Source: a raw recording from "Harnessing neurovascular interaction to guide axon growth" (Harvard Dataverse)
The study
The authors grow small vessels from human brain endothelial cells (hCMEC/D3, unlabelled) and GFP-labelled human brain pericytes in collagen/hyaluronan gels inside microfluidic devices, and test their barrier function, among other properties. No neurons are described in this assay.

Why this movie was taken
It is one of many fields, with or without thrombin, recorded for a barrier assay. 4-kDa FITC-dextran is perfused through the gel, outside the vessels; here 10 U/mL thrombin, chosen as a barrier-disrupting control, is mixed with it. File name: low-hyaluronan gel, grown without flow, day 5, 1 uL/min. Cells and dye are inferred from the paper. Grey is 488 nm fluorescence: GFP (bright cells) and dextran (diffuse) share one channel; dye-excluding cells or lumens look dark. Single confocal plane, 0.82 um/pixel (stated scale; images smoothed and shrunk from 1024 to 768 px), 61 frames, 60 s apart, 0 to 60 min. Time 0 is frame 1; perfusion onset is unrecorded. Contrast is fixed, gamma 0.7. Frames are not registered, so gel or focus drift can move cells or take them out of plane. Fields from one device may overlap, and a field need not contain a lumen.

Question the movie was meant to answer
How is the dextran distributed over time, inside and outside any vessel lumens, during perfusion with thrombin?

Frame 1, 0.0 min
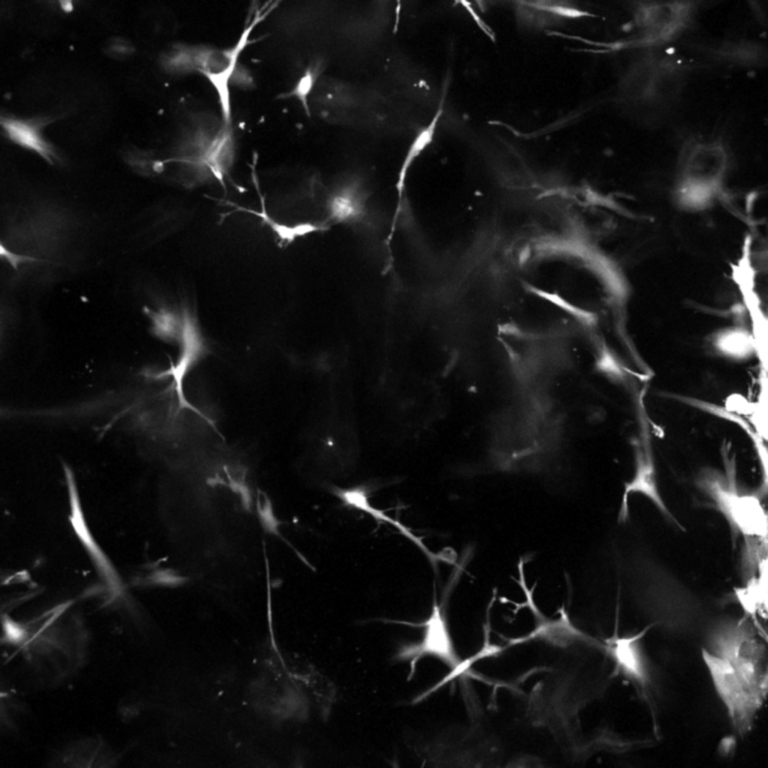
Human brain endothelial cells and pericytes share a soft collagen/hyaluronan gel here. The endothelial cells should assemble tubes sealed by tight and adherens junctions, while pericytes settle on the outer wall and help stabilise it. Barrier function is tested from outside in: 4-kDa dextran, small enough to diffuse readily through the gel, surrounds the vessels, and an intact endothelium should keep it out of the lumen. In other endothelia, thrombin activates PAR1 and drives RhoA-dependent actomyosin contraction, which pulls junctions apart, so added thrombin should let dextran in.

At this moment the gel appears to hold little or no dextran, since the matrix between cells is nearly black; the signal comes almost entirely from pericyte GFP. The pericytes are well spread, with spindle-shaped or stellate bodies and long branched processes, some reaching neighbouring cells, as expected of cells gripping and probing a fibrous matrix. They crowd along one side of the field, perhaps at a gel border or a larger structure. Elsewhere one curves in an arc around a dark space, possibly hugging an unlabelled vessel, but empty gel would look equally dark. Endothelial cells and lumens will therefore become recognisable only if arriving dextran outlines them, so barrier state cannot yet be judged.

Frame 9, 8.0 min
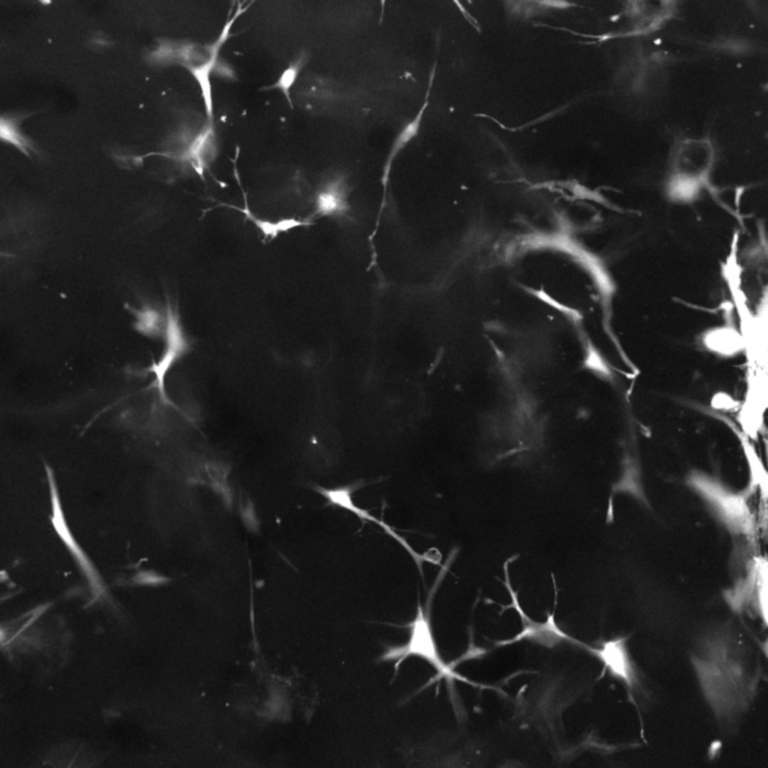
Dextran is now beginning to enter this part of the gel. The matrix stays nearly black for the first few minutes, then lifts to a faint haze between about 4 and 8 minutes, even far from any pericyte. Pericyte GFP would not brighten cell-free matrix like this, so the small dye is probably spreading through the water-filled collagen/hyaluronan mesh, carried by diffusion and perhaps slow interstitial flow. Thrombin, a much larger molecule at about 37 kDa, may lag behind it.

A small darker patch beside the pericyte at the upper left edge could be a dye-excluding cell or lumen, but contrast is still too low to tell. The space under the arched pericyte does not yet stand out from the gel, so barrier state remains open.

The pericytes keep their overall shapes. They shift together in one direction while some processes fade and others sharpen, which fits gel and focus drift rather than migration or thrombin-driven retraction.

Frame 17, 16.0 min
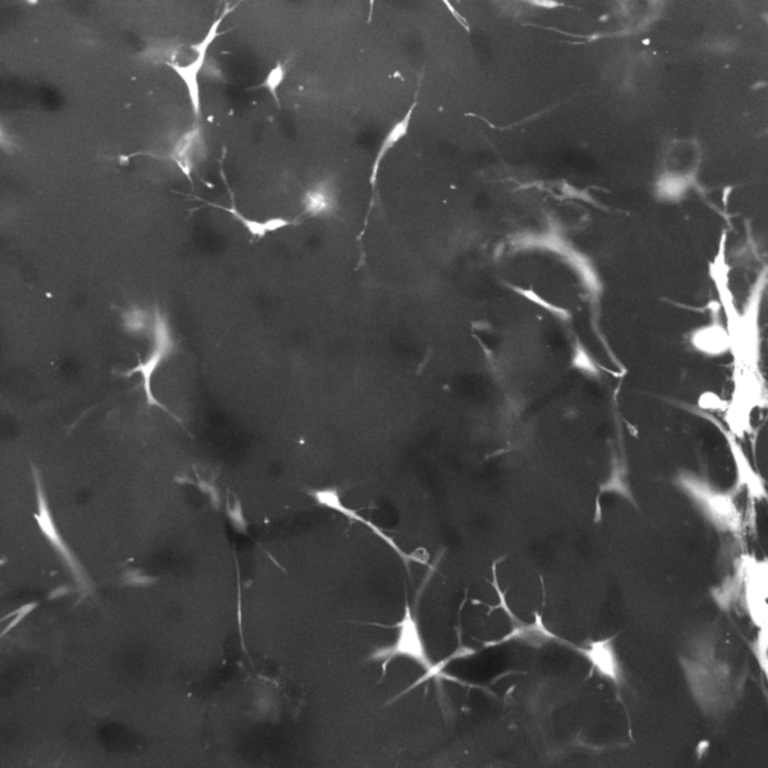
Dextran is now filling the gel and revealing the unlabelled cells by exclusion. The matrix brightens steadily from 8 to 16 minutes, while many roughly cell-sized patches and a few elongated bands lag behind it, including the patch at the upper left edge suspected earlier. The small patches are probably endothelial cell bodies, whose membranes exclude dextran even without a sealed vessel. The bands, one below the arched pericyte and another leading toward the branched pericytes lower down, could be endothelial cords or narrow tubes. Pericytes lie against several dark zones, including one under a bridging process, consistent with contact between the two cell types.

The arch itself encloses matrix about as bright as the surrounding gel, which argues against a large sealed lumen there.

No dark structure clearly refills, so thrombin-induced leakage is not evident, though solid cells would stay dark regardless. Pericytes keep their shapes as the field drifts, without obvious contraction.

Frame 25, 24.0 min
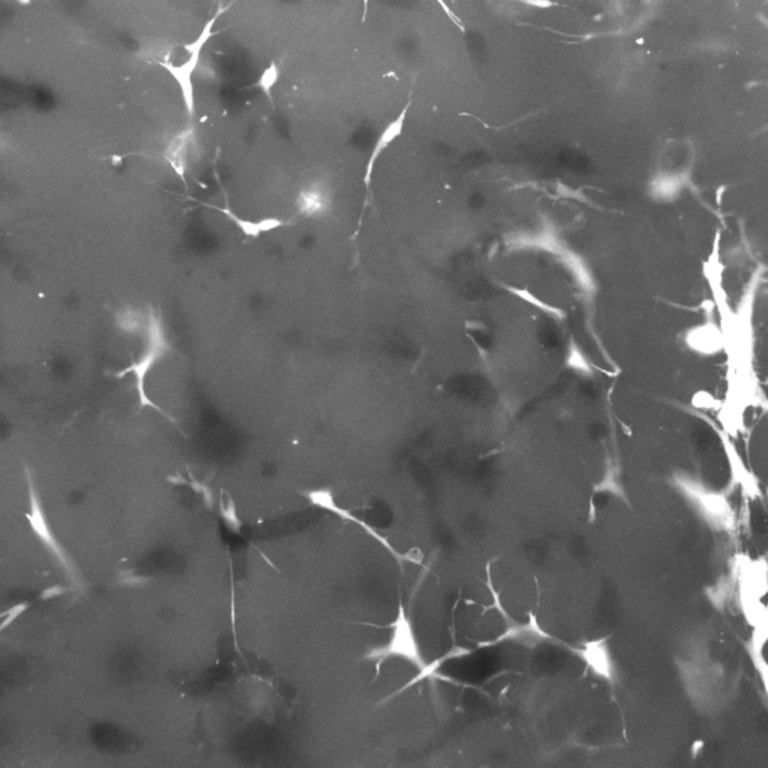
Dextran keeps accumulating in the gel between 16 and 24 minutes, and the unlabelled cells and cords still exclude it. The matrix brightens steadily without an obvious plateau, so supply still outpaces any equilibration. It remains slightly dimmer toward the crowded pericytes, so dye may be arriving mainly from the opposite side.

The straight band running between two pericytes in the lower left half is now clearer, with a rounded dark body at its end, as is the thinner band below the arch. Both could be endothelial cords or narrow tubes. The pocket under the bridging pericyte and a space enclosed by a curved pericyte beside the crowd also stay dark, which supports pericyte contact with unlabelled cells or vessels.

The bands do lighten somewhat, but light from dye above and below them could explain this, so it is not proof of leakage. Pericyte processes keep their lengths and branching as the field drifts, so thrombin has caused no visible retraction.

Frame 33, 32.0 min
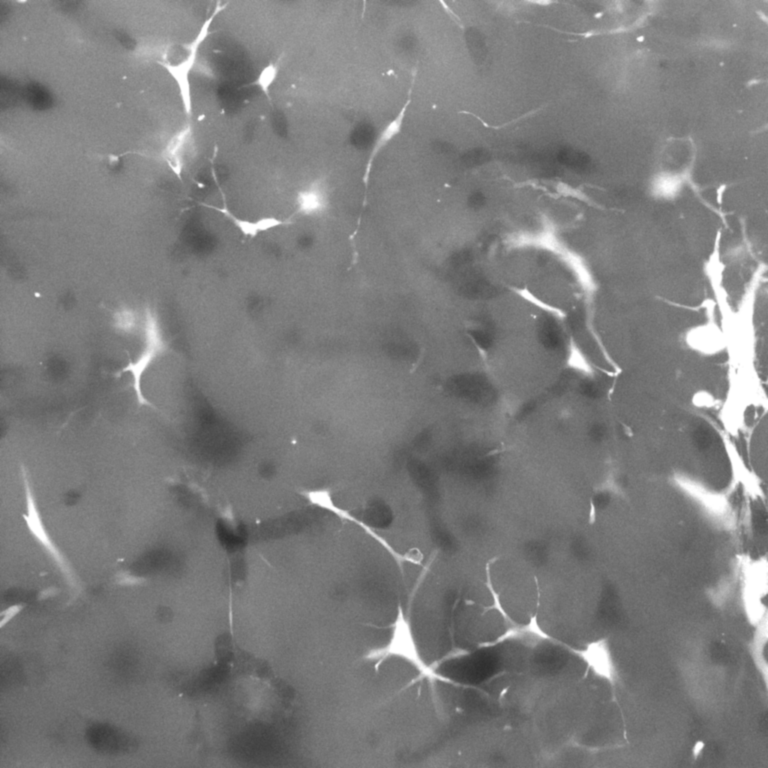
The gel is still loading with dextran and has not levelled off, though more slowly than before: the matrix brightens smoothly from 24 to 32 minutes, including near the crowded pericytes, where it had lagged. The slowing fits a shrinking concentration difference between the supply and the gel.

The unlabelled cells continue to exclude dye and now show clearer branching. The straight band in the lower left half meets its dark rounded body at a junction, from which a short second arm points along a thin pericyte process toward another dark cluster. Only the pericyte process spans the gap, where the gel is nearly as bright as elsewhere, so the two dark groups are not shown to be joined. A curved band in the centre has also sharpened. Branching cords with pericyte processes alongside fit early endothelial tubes, though no wall or open lumen is resolved.

The straight band is paler than the bodies at its ends. It could be a lumen holding some dextran, or simply a thin structure blurred by dye above and below. It keeps about two thirds of the gel's brightness as both rise, so it is not filling selectively, and thrombin-induced leakage remains unproven. The pericyte below the arch fades while nearby dark cells sharpen, which suggests focus drift rather than retraction.

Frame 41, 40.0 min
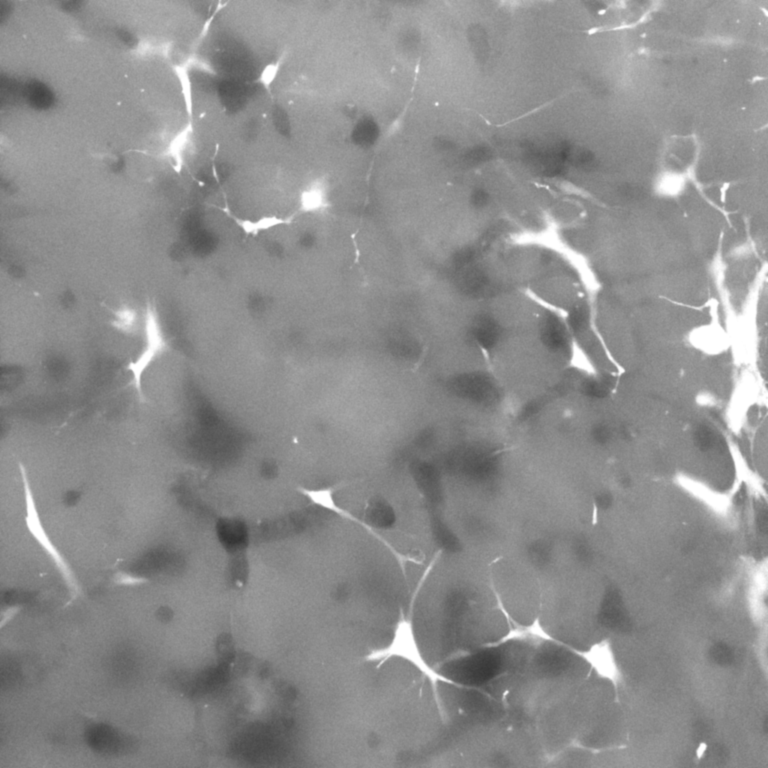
Dextran is still entering the gel faster than it leaves: the matrix brightens gradually between 32 and 40 minutes, at first more slowly than in the previous interval and then a little faster again from about 39 minutes, and the cells stand out against it. Individual dark bodies keep excluding the dye, so their plasma membranes probably remain intact, although this says little about the junctions between cells.

The dark junction in the lower left half now shows a third arm, toward the upper left, as the pericyte signal over it fades. This supports a branching endothelial cord. Its straight arm looks mottled but stays at about 70% of the gel's brightness, so it lightens only in step with the gel. This could mean a row of cells, vacuoles or a narrow lumen only partly filled. The thin pericyte process below the junction fades, and the gap it crossed toward the lower cluster is only slightly darker than the gel.

No band fills abruptly, so thrombin-induced leakage remains unproven. Some pericyte processes dim while neighbours and a dark band beside the branched pericyte sharpen, which fits slow focus drift better than contraction.

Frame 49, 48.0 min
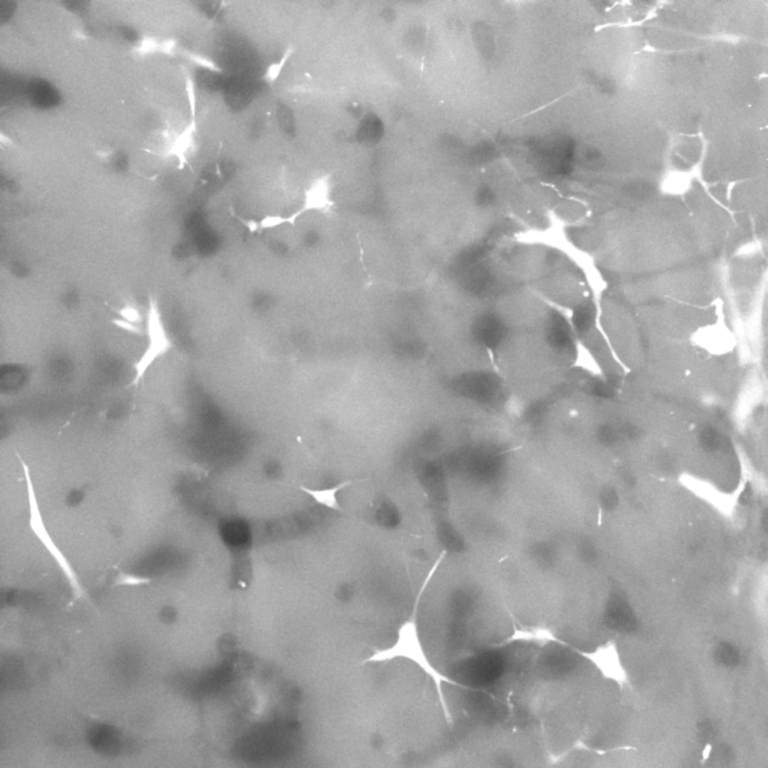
Dextran loading speeds up at the start of this interval: until about 43 minutes the whole gel brightens at roughly 4 units a minute on a linear scale, against about 2 in the mid-30s, then slows again by 48 minutes. Sister thrombin fields show the same rise at the same time, so it reflects a shared change in dye supply, gel position or recording, not local leakage.

Dye now outlines finer unlabelled structures. Thin dark strands have sharpened between the arched pericyte and the crowded ones, one of them curving around open matrix. They are probably slender endothelial processes or sprouts, since they are much narrower than the cell bodies; GFP-poor pericyte processes are another possibility. They are too thin to show whether they contain a lumen.

The mottled arm at the lower-left junction keeps its pattern and remains at about 70% of the gel's brightness even while the gel brightens faster. This favours a row of cells or vacuoles, or light from dye above and below, over progressive leakage into a lumen, but a slow leak could be too small to see.

The long pericyte process near that arm disappears and the crowded pericytes dim, while their neighbours sharpen. Cell bodies do not visibly round up, so continued focus drift explains this better than thrombin-driven contraction.

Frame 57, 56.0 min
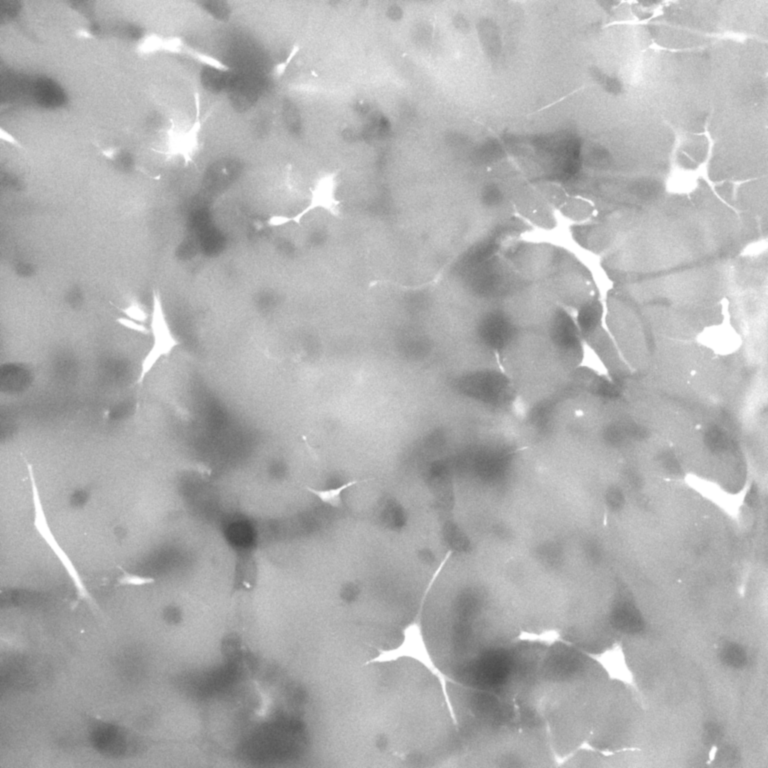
Dextran loading continues at a slower pace: the gel brightens by about a tenth between 48 and 56 minutes, at roughly half the rate of the previous interval, while the unlabelled cells still exclude dye. The slowing is consistent with an approach to balance between supply and loss, but the gel is still filling and no plateau is reached.

The straight dark strand beside the arched pericyte sharpens and can now be followed to a pericyte at the edge of the crowd. A thin, curved GFP-positive process also comes into view beside the dark body at the arch's other end. These long, slender links suggest that both cell types reach across the gel, but they emerge as the crowded pericytes fade and the field drifts, so focus change explains them better than growth.

The lower-left arm looks softer, but its mottling persists and it stays at about two thirds of the gel's brightness, so dye is not visibly filling it. The dark zone under the bridging pericyte lightens slightly relative to the gel as nearby pericyte processes leave focus, which blur could produce. Pericyte bodies do not round up. Thrombin-induced leakage or contraction remains undemonstrated, and without a resolved lumen, continued exclusion cannot prove an intact barrier.

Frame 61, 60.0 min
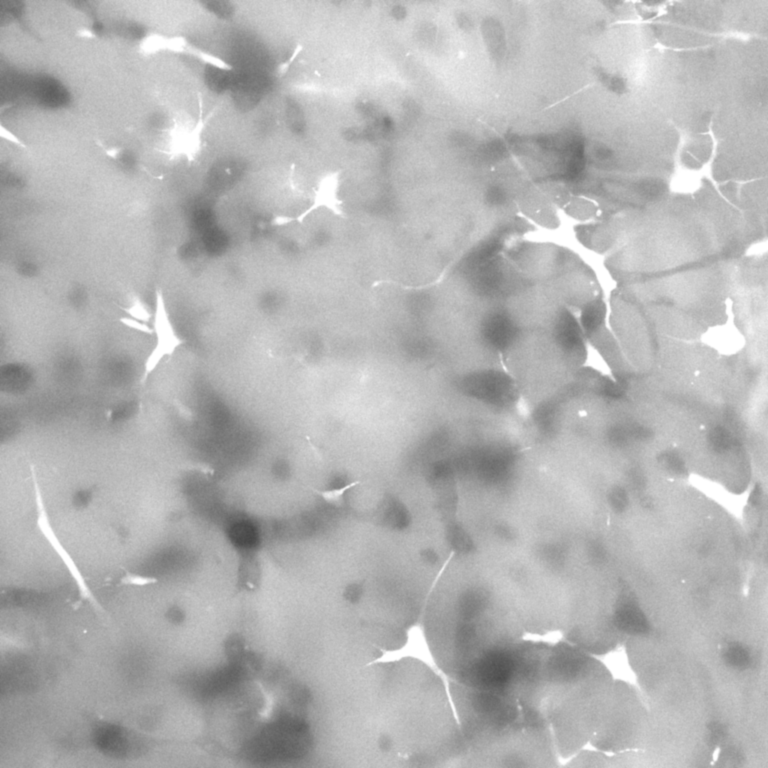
The gel is still taking up dextran at the end. The matrix brightens by a further 5% or so over these four minutes, nearly the same pace as in the previous interval, with little change only in the last minute. Supply therefore still exceeds loss, and one flat minute is too short to show a plateau. The unlabelled cell bodies and the cord junction in the lower left half still exclude dye after an hour, so most of these cells probably keep intact plasma membranes.

The curved pericyte process beside the arch's dark body now runs continuously up to that body, supporting close pericyte contact with an unlabelled cell or cord. At the same time the arched pericyte's long tail fades without its cell body shortening, so a slight focus change explains both better than growth or retraction.

Overall, the movie shows dextran loading the gel around persistently dark cells. The straight cord arm stays near two thirds of the gel's brightness to the end, so it shows no selective filling. Without a resolved lumen, the movie shows neither thrombin-induced leakage nor an intact endothelial barrier.

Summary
Human brain pericytes and unlabelled cells, probably mostly endothelial, share a porous gel that 4-kDa dextran can enter. Cells exclude the dye with their plasma membranes; a sealed vessel would also need tight junctions to keep it from its lumen. At 0 min the matrix is nearly black and pericyte GFP dominates. Dextran arrives as a haze between about 4 and 8 min. By 16 min it outlines dark cell bodies and bands, then accumulates, reaching the matrix near the crowded pericytes several minutes later than the opposite upper corner. Loading is fastest around 14 to 18 min, slows to about half by the mid-30s, picks up briefly at about 39 to 43 min, as in sister fields, and slows again. It is still rising by about 5% over the last four minutes. Dark bodies persist, including a branched cord junction, so most of these cells probably stay intact. In other endothelia, thrombin activates PAR1 and RhoA-myosin signalling that raises permeability (PMC8987612), with barrier resistance falling within 3 minutes in aortic endothelium (PMC10717653), but no such response is visible here. Pericyte bodies do not round up; their processes appear and vanish as focus drifts, which could hide modest retraction.

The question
The movie answers this partly. Outside the cells, dextran goes from essentially absent (0 min) to detectable (8 min), widespread (16 min) and still slowly rising (56 to 60 min), while individual cells remain dark (32, 48 and 60 min). Inside lumens, it gives no answer: no wall enclosing an open lumen is resolved. The straight cord arm lightens only in step with the gel, staying at about 65 to 70% of its brightness from 16 to 60 min. That argues against progressive filling and fits solid cells, light from dye above and below, or a narrow lumen that equilibrated early. Neither thrombin-induced leakage nor an intact barrier is shown, and this field alone has no matched thrombin-free comparison. Dark bodies also persist in a thrombin-free static movie from another day, so persistence does not by itself report on thrombin.

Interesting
1. A pericyte near the upper right holds a looped process, closed in the plane from 0 to 48 min; its crossbar then partly fades by 56 to 60 min, probably with focus. The space inside brightens in step with the gel. It could be wrapping matrix, a leaky tube or thin processes crossing the plane. I am confident of the loop, not of its meaning. Z-stacks with CD31 and collagen IV staining would distinguish these.

2. Pericytes lie against dark bodies and cords, as under the bridging process (16 to 48 min). This suggests selective contact with endothelium, with moderate confidence, since projection through focus or chance could mimic it. Labelled endothelial cells, 3D contact measurements and randomised positions would test it.

3. Slender dark strands link the arched pericyte toward the crowd (faint by 40 min, clear from 48 to 60 min). They may be endothelial sprouts or GFP-poor pericyte processes; their identity is a guess, and drift probably explains their appearance. Endothelial and pericyte membrane labels would identify them, and registered z-stacks would show whether they grow.

